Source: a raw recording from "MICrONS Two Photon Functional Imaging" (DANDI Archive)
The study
Excitatory neurons in about a cubic millimetre of one male mouse's visual cortex (P75-81), where the primary and three higher visual areas meet, were imaged over several days with a two-photon mesoscope. The tissue was later reconstructed by electron microscopy to relate visual responses to synaptic wiring.

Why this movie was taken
It is one unselected excerpt of many scans sampling the volume, and may be uneventful. The mouse is awake, head-fixed on a treadmill, with stimuli in its left visual field. Single grey panel: GCaMP6 in excitatory neurons, brighter as calcium rises with firing. One plane 410 µm deep (field 5 of 8), 1100 x 620 µm, 2.5 µm per pixel; 188 frames over 59.38 s, about 0.32 s each. Screen: 3D scene to 3.8 s; sports 3.9-13.9; film 14.0-23.9; sports 24.0-34.0; 3D scene 34.1-44.1; film 44.2-54.1; sports from 54.2 s. Treadmill speed is near zero (3 s means at most 0.2 cm/s, from 18 s); pupil radius is 12-16 camera pixels until 18 s, 64-66 at 30-39 s, 20 at 48-51 s, 41 at the end. Two raw frames are averaged per frame, lightly smoothed, at fixed contrast; motion and bleaching are uncorrected. The picture may be rotated or mirrored.

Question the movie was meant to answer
Which cells in this plane change in brightness, when, and does any change relate to the stimuli, pupil or treadmill movement?

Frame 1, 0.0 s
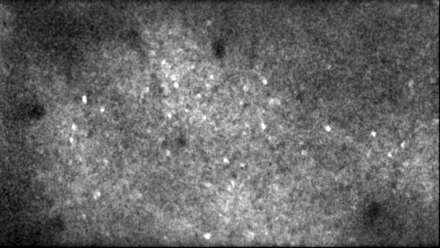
This plane, 410 µm down and probably in layer 4, holds excitatory neurons embedded in a dense felt of dendrites and axons, the neuropil. In visual cortex generally, layer 4 cells receive thalamic input and pass it to other layers, while local inhibition keeps firing sparse and selective. When a neuron spikes, calcium enters through voltage-gated channels and binds GCaMP6. Fluorescence rises within tens to hundreds of milliseconds and fades over roughly a second or less, so each 0.32 s frame reports recent firing rather than single spikes. The experiment asks which cells follow the changing video clips and which follow arousal, read from pupil size and running.

The mouse is now still, with a small pupil, which suggests quiet, low-arousal wakefulness, while a 3D scene plays. A few dozen compact, soma-sized spots stand out from the grainy neuropil, scattered across the plane with a looser group in its upper middle; most neurons are too dim to separate from it. The bright cells may be firing, or may simply have high resting calcium or indicator expression; one frame cannot tell. The round dark gaps are probably blood vessels, which lack GCaMP, and the broader dim areas may lie under surface vessels or express less indicator.

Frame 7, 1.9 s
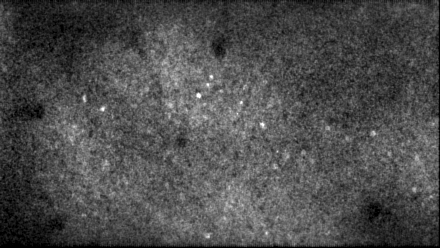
The population is quieting after a shared bout of activity: over about 1.5 s the neuropil dims across the plane, and many of the cells that were bright at the start fade with it. The upper-middle group loses several members, and the cell below the central vessel gap sinks into the background by about 1.3 s. Those fading cells had therefore probably fired just before or around the start, and GCaMP6 is now reporting calcium being cleared; high resting expression alone would not decay.

The quieting is selective. Two cells on the left and one right of centre stay visible, which fits either continued firing or steady high baseline, while a cell in the central group becomes clearly brighter by 1.9 s, probably after new spikes.

The 3D scene runs throughout, so no clip change explains the decline. In quiet wakefulness, cortical networks often fluctuate together, and this could be one such trough, though a small focal shift could also contribute to the dimming.

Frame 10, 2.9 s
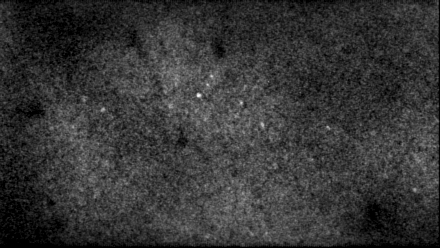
The population sinks further into its trough, so few neurons are probably adding new spikes while pumps and exchangers clear calcium from those that fired earlier. The neuropil, which pools signals from many dendrites and axons, dims gradually across the whole plane through 2.9 s. This breadth fits a network-wide drop in excitatory drive better than the silencing of a few cells.

Individual cells leave at different times. The leftmost cell fades by 2.2 s, while its neighbour and the cell right of centre hold until 2.5 s and then weaken. Steady high baseline therefore no longer explains these three well. A cell farther right is still clear at 2.5 s and nearly lost by 2.9 s. The brightest central cell persists, through continued firing or high resting calcium.

The 3D scene is still playing and the pupil is still small. Vessel gaps stay in place, so sideways movement is not the cause, but a slight focal drift remains possible.

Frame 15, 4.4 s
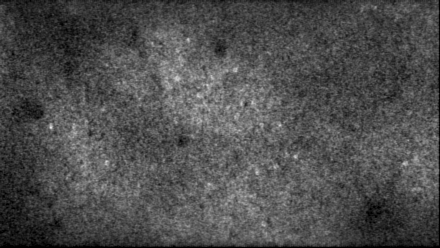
The trough ends and the network becomes active again, just after the screen switches from the 3D scene to sports at 3.9 s. The neuropil stays dim through 3.8 s, lifts slightly across the plane at 4.1 s and clearly by 4.4 s, most strongly in the upper-middle and left patches. Such a rise probably reflects many axons and dendrites becoming active together. An abrupt scene change typically drives thalamic and cortical input within about 100 ms, and GCaMP6 adds its own delay, so the timing fits a visual response. One transition cannot exclude a spontaneous upswing.

The active set also changes. A cell beside the left vessel gap and several right of centre emerge at 4.4 s, probably after new spikes, whereas one upper-middle cell was already visible at 3.8 s, too early to credit confidently to the clip. The persistent central cell fades by 4.4 s, making steady high calcium less likely, although subtle changes in the vessel gaps suggest a focal shift may contribute to this turnover.

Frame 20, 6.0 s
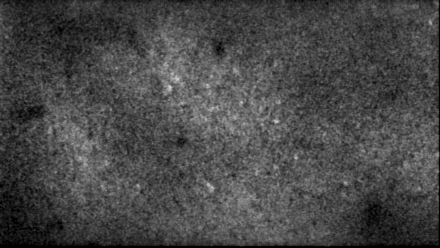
The network's surge after the switch to sports is brief. The neuropil stays raised through 4.8 s, sinks across the plane by 5.4 s and recovers only slightly by 6.0 s, while the clip continues. A strong onset response followed by adaptation and recruited inhibition would produce this, though so would a spontaneous fluctuation.

Individual cells take turns within the surge. The cell beside the left vessel gap stays bright through 4.8 s, then fades steadily and is nearly lost by 6.0 s. Two adjoining cells below centre emerge at 4.8 s, stay bright through 5.4 s and then weaken, and a cell to their right brightens and fades over a similar period. As these decline, another upper-middle cell strengthens from 5.4 s, and one right of centre appears at 5.7 s. Different cells are probably spiking to different moments of the clip, as selective neurons would. Because some brighten while the neuropil dims, a uniform brightness change cannot explain them. Without repeats of the clip, selectivity remains a guess.

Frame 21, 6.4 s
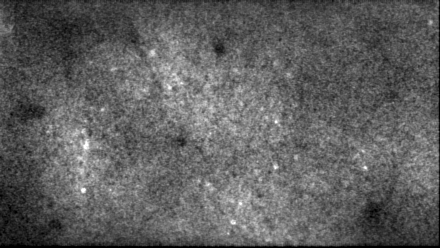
A second population-wide surge begins, and this time no clip change accompanies it: the sports clip has been running for about 2.5 s. Between 6.0 and 6.4 s the neuropil brightens across much of the plane, most clearly in the left and upper-middle patches, so many axons and dendrites probably became active together. A cut or movement within the clip could drive this, as could a spontaneous upswing, which weakens the case for tying the 4.4 s rise to the switch alone.

Scattered cells join within one frame. A compact cell at lower left and an elongated spot in the left patch, perhaps two touching cells, stand out sharply, as do others near the bottom, right of centre and far right. Such abrupt onsets fit short spike bursts, with calcium entering faster than it is cleared. Meanwhile the pair below centre keeps fading. The vessel gaps hold position, but a brief focal shift could still add to this turnover; a gradual decay would favour firing.

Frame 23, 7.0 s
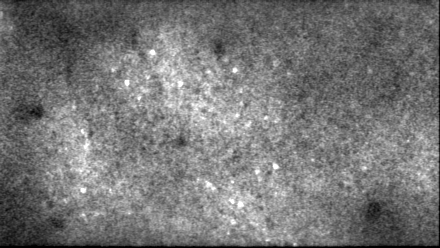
The second surge recruits more of the network, and its active set shifts within about half a second. In the upper-middle group, a cell already faintly active brightens sharply by 6.7 s as a neighbour to its lower left emerges. A third strengthens through 7.0 s, and one near the upper vessel gap follows, clear only by 7.0 s. Below centre, two close cells brighten by 6.7 s and the cell to their upper right intensifies. Neuropil stays raised, especially upper-middle, so these neurons are probably spiking amid shared excitatory input.

Early participants are already waning: the far-right cell fades stepwise, as do the elongated spot in the left patch and a cell near the bottom. Such gradual loss supports firing followed by calcium clearance, although small changes in the vessel gaps leave a focal contribution possible.

The sports clip continues and the pupil remains small, so neither a clip switch nor strong arousal explains the recruitment; changing clip content or spontaneous activity could.

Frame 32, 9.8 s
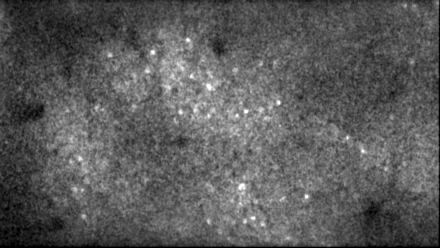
The second surge eases in two steps, and a different set of neurons takes over. Neuropil peaks near 7.0-7.3 s, slips by about 8.3 s, holds with a slight rebound to 9.2 s, and then falls across the plane by 9.8 s, so shared synaptic drive has probably weakened. The cell above the central vessel gap switches on by 7.3 s, stays bright until 9.5 s and only begins to fade at 9.8 s. That plateau outlasts the usual decay from one short burst, suggesting continued firing. The adjoining pair below centre stays bright to about 8.6 s and then declines, while a lower-left cell fades steadily from its peak near 6.4 s, supporting calcium clearance after firing.

By 9.5 s new cells emerge below centre, to its right and in the upper-middle group, and several sharpen by 9.8 s although the neuropil is falling. Sparse, selective spiking could produce this, perhaps driven by new content in the ongoing sports clip. However, the central and lower-right vessel gaps change appearance by 9.8 s, so a focal shift may have brought some of these cells into view. The pupil remains small, so a strong rise in arousal is unlikely.

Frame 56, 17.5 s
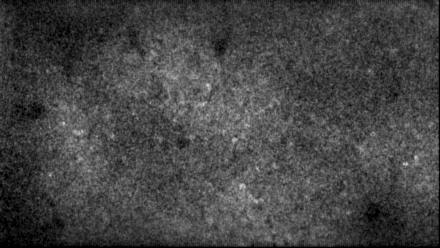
The network passes through a brief low, partly recovers, and then surges around the switch from sports to film at 14.0 s. Neuropil reaches a minimum near 10.5 s, climbs again by about 12 s with the sports clip still running, and slips back by 13.7 s. Most of the cells lit at 9.8 s fade over this time, although a few in the upper-middle group persist. Their staggered loss fits calcium clearance, and the unprompted recovery shows that the network can rise without a switch.

Scattered neurons, including one in the left patch, are already bright at 13.7 s, so the film cannot have recruited them. Neuropil starts to lift within about 0.3 s of the switch, and by 14.9 s it has brightened across the plane, most in the upper-middle and left patches, while a neighbour joins the left cell. This second rise after a switch is compatible with a visual onset response, but no stronger than that.

The left pair stays bright at 16.2 s, probably through continued firing, then fades. By 17.5 s neuropil and most cells have sunk, while two far-right cells stand out. The film continues and the pupil is still small, so adaptation or a spontaneous trough could explain the fall; a focal shift may contribute.

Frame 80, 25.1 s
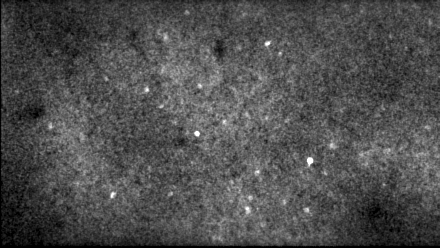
The network sinks into its longest low so far, about as deep as the one near 3.5 s, and then a different, strongly active set of neurons takes over. From about 18 to 23 s the neuropil stays dim across the plane, and almost no somata stand out at 20.0 s, so shared drive is probably weak. One cell right of centre, faint at 18.7 and 20.0 s, becomes bright by 21.3 s, strengthens further to about 24.8 s and stays intense at 25.1 s. That far outlasts decay from one burst, implying sustained firing, with neighbours still quiet. It begins during the film, but also just as the pupil starts to widen, from 26 camera pixels at 18-21 s to 42 at 21-24 s. Arousal is therefore as good a candidate as the clip: activity in cortical noradrenergic and cholinergic axons tracks pupil size (PMC10238096), and these transmitters reshape neuronal responses.

Neuropil begins to lift about 0.8 s before the switch to sports at 24.0 s and keeps rising through 25.1 s, as a dozen or more scattered cells brighten, most of them after the switch. The cell beside the central vessel gap was faintly active just before it. The new clip may have added recruits but did not start the rise, so this third rise near a switch does not strengthen the visual-onset account. The treadmill is nearly still, arguing against running. The central gap looks fainter, so a focal shift may have revealed some cells.

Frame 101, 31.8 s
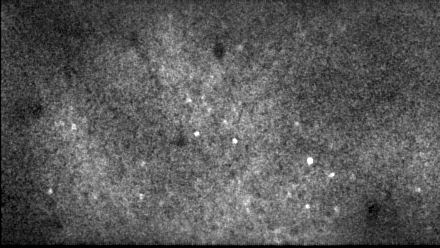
The surge around the switch to sports peaks near 25.7-26.0 s, when a far lower-left cell and a cluster below centre join it, then ebbs slowly. Neuropil dips, holds a plateau to about 28 s and settles into a shallow low at 29.5-30 s, well above the low near 20 s. Most cells fade over this time, probably as shared drive weakens and calcium is cleared. The lower-left cell, which lit up within one frame at 25.4 s, outlasts the others and then dims gradually, as expected after prolonged firing.

By 31.8 s the neuropil recovers and a partly new set appears, including a sharp cell right of the central one, present from 30.8 s, and others in the left patch and lower right. Sports is still playing, so no switch explains this. The pupil is wide by 30 s, yet few cells are active at 29.5-30.5 s, so arousal does not simply raise firing everywhere, though it may shape the recovery.

The intense cell right of centre has now stayed bright for about 10 s, across the clip change and the low. That weakens a film-driven reading. Arousal-linked firing fits its timing, since the pupil has stayed large throughout; abnormal calcium handling or a focal shift onto a constantly bright cell remain possible.

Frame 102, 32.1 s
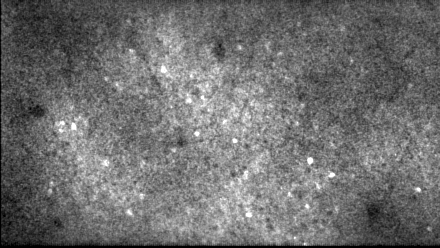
The recovery accelerates into a plane-wide surge, again with no clip switch behind it, as at 6.4 s. Within a single 0.32 s frame the neuropil brightens across most of the plane, most clearly in the left and upper-middle patches, so many axons and dendrites probably became active together. A neuron in the upper-middle group goes from indistinguishable to sharply bright, several left-patch cells intensify, and others emerge at lower left, below centre and far right, as short spike bursts would produce.

The recruitment is not uniform: the two central cells and one at lower right stand out less as their surroundings brighten, which fits them firing no more while others start.

Sports has run for about 8 s, so a change within the clip or a spontaneous upswing are candidates. The pupil is already wide and the treadmill nearly still; high arousal may amplify such a surge, but running does not explain it. The left vessel gap looks sharper, so a focal shift may add to the turnover.

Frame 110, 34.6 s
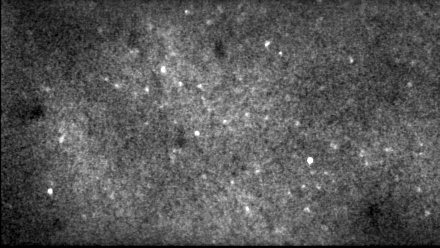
This surge peaks and collapses while the pupil stays wide, so high arousal alone does not set the network's moment-to-moment activity. Neuropil peaks near 32.4-32.7 s, together in all patches including the far right, where a cluster of cells emerges, and stays high to about 33.5 s. It is the broadest recruitment of neurons so far, with about twice as many bright cells as in the earlier surges. Neuropil then falls across the plane by 34.6 s, probably as shared excitatory drive wanes and calcium is cleared.

Neurons follow different courses within it. A cell to the right of the upper vessel gap brightens within 0.32 s at 32.4 s, stays bright to about 34.3 s and only begins to fade at 34.6 s. The lower-left cell strengthens and remains bright as its surroundings dim, suggesting continued spiking. The sharp cell right of the central one stands out less by 32.4 s.

The decline begins before the switch to the 3D scene at 34.1 s and continues 0.5 s after it, with no general onset rise yet, which weakens a consistent visual-onset account. The intense cell right of centre holds steady through the surge and the decline, so its firing is not tied to the shared drive.

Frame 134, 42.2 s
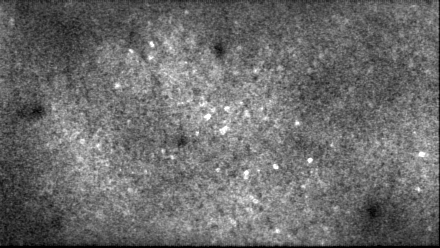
The network settles into a moderate low during the 3D scene, then a largely new set of neurons takes over. Neuropil dims to a minimum near 37.2-37.5 s, not as deep as the low near 20 s, leaving only a handful of bright cells as the lower-left neuron fades. With no onset rise for several seconds after the switch, this clip change did not recruit the plane. The pupil stays wide until about 39 s, so arousal alone does not sustain firing either.

Activity returns in steps: neuropil starts climbing by about 38.5 s, one left-sided upper-middle neuron is bright by 39.4 s, and scattered cells rise by 41.0 s. By 42.2 s a central cluster, an upper-middle trio and several cells below and right of centre join, probably through shared excitatory drive, clip content or a spontaneous upswing. The pupil shrinks from 66 to 46 camera pixels at 39-42 s, so the network becomes more active as arousal falls, although the climb began first.

The two most persistent cells, beside the central vessel gap and right of centre, wane between 39.7 and 42.2 s. Both had brightened as the pupil widened and now weaken as it narrows, which fits arousal-linked firing better than a constant calcium abnormality. The tissue moves sideways by no more than about 1 µm, too little for this exchange; a small focal change cannot be excluded.

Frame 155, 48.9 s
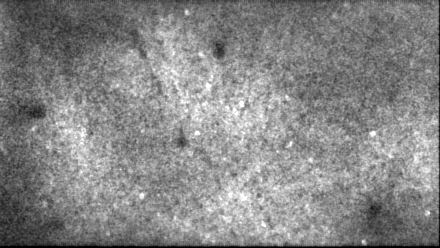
The network's last active set winds down while the neuropil climbs to its highest level so far with few bright cells. The central cluster stays bright at 43.2 s, with more upper-middle cells joining, but is already fading by 44.5 s and mostly lost by 47.6 s. Its staggered decline fits waning spiking and calcium clearance. A lower-right cell is bright from 43.5 s, before the switch to film at 44.2 s, so the film did not recruit it. After the switch the neuropil first dips, to 45.1 s, then climbs in steps and passes its pre-switch level near 46 s. That delay is too long for a prompt onset response, although content of the film could drive the slow climb.

From about 45.7 to 48.6 s the neuropil keeps rising as the number of bright somata falls from about 30 to 18. By 48.9 s only scattered neurons, including ones far right and at lower left, stand out. Many axons and dendrites, possibly of cells outside this plane, are probably active without strongly driving these somata; in layer 2/3 too, much of the neuropil's shared signal does not reach nearby cell bodies (PMC5519560). The pupil has shrunk to 20 pixels; in other work, such low arousal accompanies larger slow cortical fluctuations (PMC6331430). However, the central gap lengthens as the cell beside it reappears, and a dark vessel-like line sharpens in the upper-middle group, so a focal shift probably contributes.

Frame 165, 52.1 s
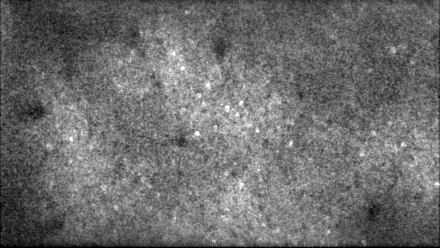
The neuropil surge gives way, through one partial rebound, to sparser activity while the film continues. Neuropil peaks near 49.2 s, drops by 50.5 s, rebounds slightly to about 51.1 s and then dims across the plane to 52.1 s, probably as shared drive weakens. Somata join in steps: a left-patch cell brightens by 49.5 s, far-right and upper-middle cells by 49.9 s, and a looser central group by 50.5-51.1 s, with the rebound. Local neurons are therefore recruited late in the same episode, after the neuropil has passed its peak.

Some central cells keep brightening as the neuropil falls after 51.1 s, as selective spiking would produce. In the left patch, the early cell fades by 52.1 s while its neighbour, visible from 50.8 s, persists; the bottom cell and the lower-left cell fade.

No clip switch triggers this, and the pupil is small until at least 51 s, so high arousal is an unlikely cause; film content or spontaneous activity could be. The cell right of centre fades by 49.9 s and returns by 50.5 s as the central gap changes, so focal movement may contribute.

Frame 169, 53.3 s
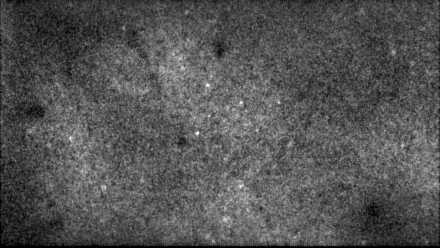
The network slides into another low while the film still plays, about a second before the next clip switch. Neuropil dims across the plane, modestly at first and most clearly between 52.7 and 53.3 s, so shared excitatory drive is probably weakening.

The central group breaks up cell by cell. Its largest member is bright until 52.4 s, weakens over the next two frames and is lost by 53.3 s, as expected when spiking stops and calcium is cleared; its lower-right neighbour fades sooner. The neuron right of centre and the far-right cells also fade. The cell beside the central vessel gap and one in the upper-middle group stay visible, through residual firing or higher resting calcium.

Against this decline, a small spot to the right of the central group stands out from 52.7 s, and the lower-left cell is clearer at 53.3 s, suggesting sparse, selective spiking. The central gap stays recognisable, but a slight focal shift could contribute to the fading.

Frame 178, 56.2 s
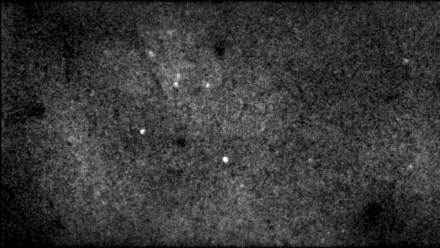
The network answers the switch to sports at 54.2 s sparsely, with a few strongly driven neurons and no plane-wide surge. Before it, the left-patch neuron brightens by 54.0 s, too early for the new clip to explain. By 54.6 s, about 0.4 s after the switch, a neuron left of the central vessel gap and one in the upper-middle group emerge, while a cell below centre is just discernible. The first and last are intense by 55.3 s and stay so through 56.2 s, suggesting repeated spiking. An upper-middle partner peaks near 55.9 s and is dimmer by 56.2 s; one frame cannot separate the end of a burst from a brief pause.

Neuropil instead dims across the plane by 56.2 s, and the left-patch cell and the one beside the central gap fade. Selective responses to the clip fit, but one switch cannot exclude coincidence. Widening pupils could contribute, yet a general arousal effect would probably recruit more cells. A dark upper-middle line sharpens, so a focal shift may add to the turnover.

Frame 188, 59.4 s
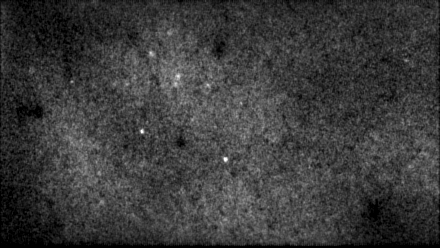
Sparse, prolonged firing continues in a few neurons, without broad recruitment of the network, for the first five seconds of the sports clip. The cells left of the central vessel gap and below centre stay intense to 59.4 s, about 4 s after they became so. One burst would normally have decayed, so they are probably still spiking, although abnormal calcium handling is possible.

The two adjoining upper-middle neurons also persist: both stay bright through about 58.7 s, strongest together near 58.1-58.4 s as local neuropil lifts modestly, after which one fades by about half and the other only slightly. Repeated firing over several seconds fits better than single bursts. The bottom cell takes a shorter turn: it lights up by 57.2 s, holds through 57.8 s and is nearly lost by 59.4 s, as expected from a brief burst and calcium clearance.

The dark upper-middle line disappears by 57.2 s and the left gap changes shape, so focus may move slightly; the two intense cells persist through this, making focal drift a poor explanation for their brightness. The partly dilated pupil brings no plane-wide rise, and without clip repeats, visual selectivity remains a guess.

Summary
Excitatory neurons in this plane sit in a dense neuropil. When they spike, calcium enters and GCaMP6 brightens; it dims as calcium is cleared. Over the minute the network alternated between shared rises in neuropil, probably common excitatory drive, and lows, while small, changing sets of somata fired. An initial bout faded by 2.9 s. Neuropil then peaked near 4.5, 7, 15.5, 25.7, 32.5, 42.3 and 49 s, the last being the strongest; the rise near 32.5 s lit the most cells. The deepest lows came near 3.5 and 18-23 s and after 55 s; those near 29.5 and 37 s were shallower. Successive surges used largely different cells, except that the 25.7 and 32.7 s sets, both with a wide pupil, overlapped more. Many cells brightened within a frame or two and faded one by one, as expected from brief bursts. A few fired longer, or handled calcium abnormally: a cell right of centre was intense from 21.3 s to about 40 s and then waned over several seconds, and two cells stayed intense from 55.3 to 59.4 s amid dim neuropil. Sideways motion stayed within about 1 µm; slight focal shifts cannot be excluded.

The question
Partly answered. Dozens of scattered cells change, in mostly different sets. No reliable plane-wide response to clip switches appears: neuropil rose within about a second of the switches at 3.9, 14.0 and 24.0 s, but the last rise began beforehand, and activity fell or dipped after those at 34.1, 44.2 and 54.2 s. Rises of 10% follow about 30% of arbitrary moments, so three of six is near chance. Individual cells may still follow clip content. Overall activity does not follow pupil size: it surged and collapsed while the pupil was wide (30-39 s) and peaked when it was small. However, a small subset does follow it: 16 of 322 cells correlate with pupil size above 0.7, against at most 9 when the pupil record is shifted in time. This rests on one dilation, so it is suggestive. The treadmill barely moved, so running is untested.

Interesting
1. Neuropil and somata usually rise together but partly separate. From about 46 to 48.6 s neuropil climbed as bright somata became fewer; at 59.4 s two somata are intense in dim neuropil. Incoming axons may be active without driving local spikes. Moderately sure, since focus and display limits affect both. Test: label thalamic axons and local somata with different indicators.

2. Some positions light up again during different clips: the cell below centre at 0.0 s (3D scene) and 59.4 s (sports), and one far-right cell at 0.0 and 48.9 s (film). These may be the same neurons, responding to features shared across clips or to internal state. Fairly sure of the positions, unsure of the cause. Test: register the cells and repeat each clip.

3. The intense cell right of centre strengthened as the pupil widened from 21 s, outlasted two clip changes and two lows, and waned as the pupil narrowed. It may be driven by arousal; slow focal movement or unhealthy calcium could mimic this. Several cells joined it at different moments, which argues against one focal shift. Unsure. Test: follow these cells through many dilations, and examine their matched electron microscopy.

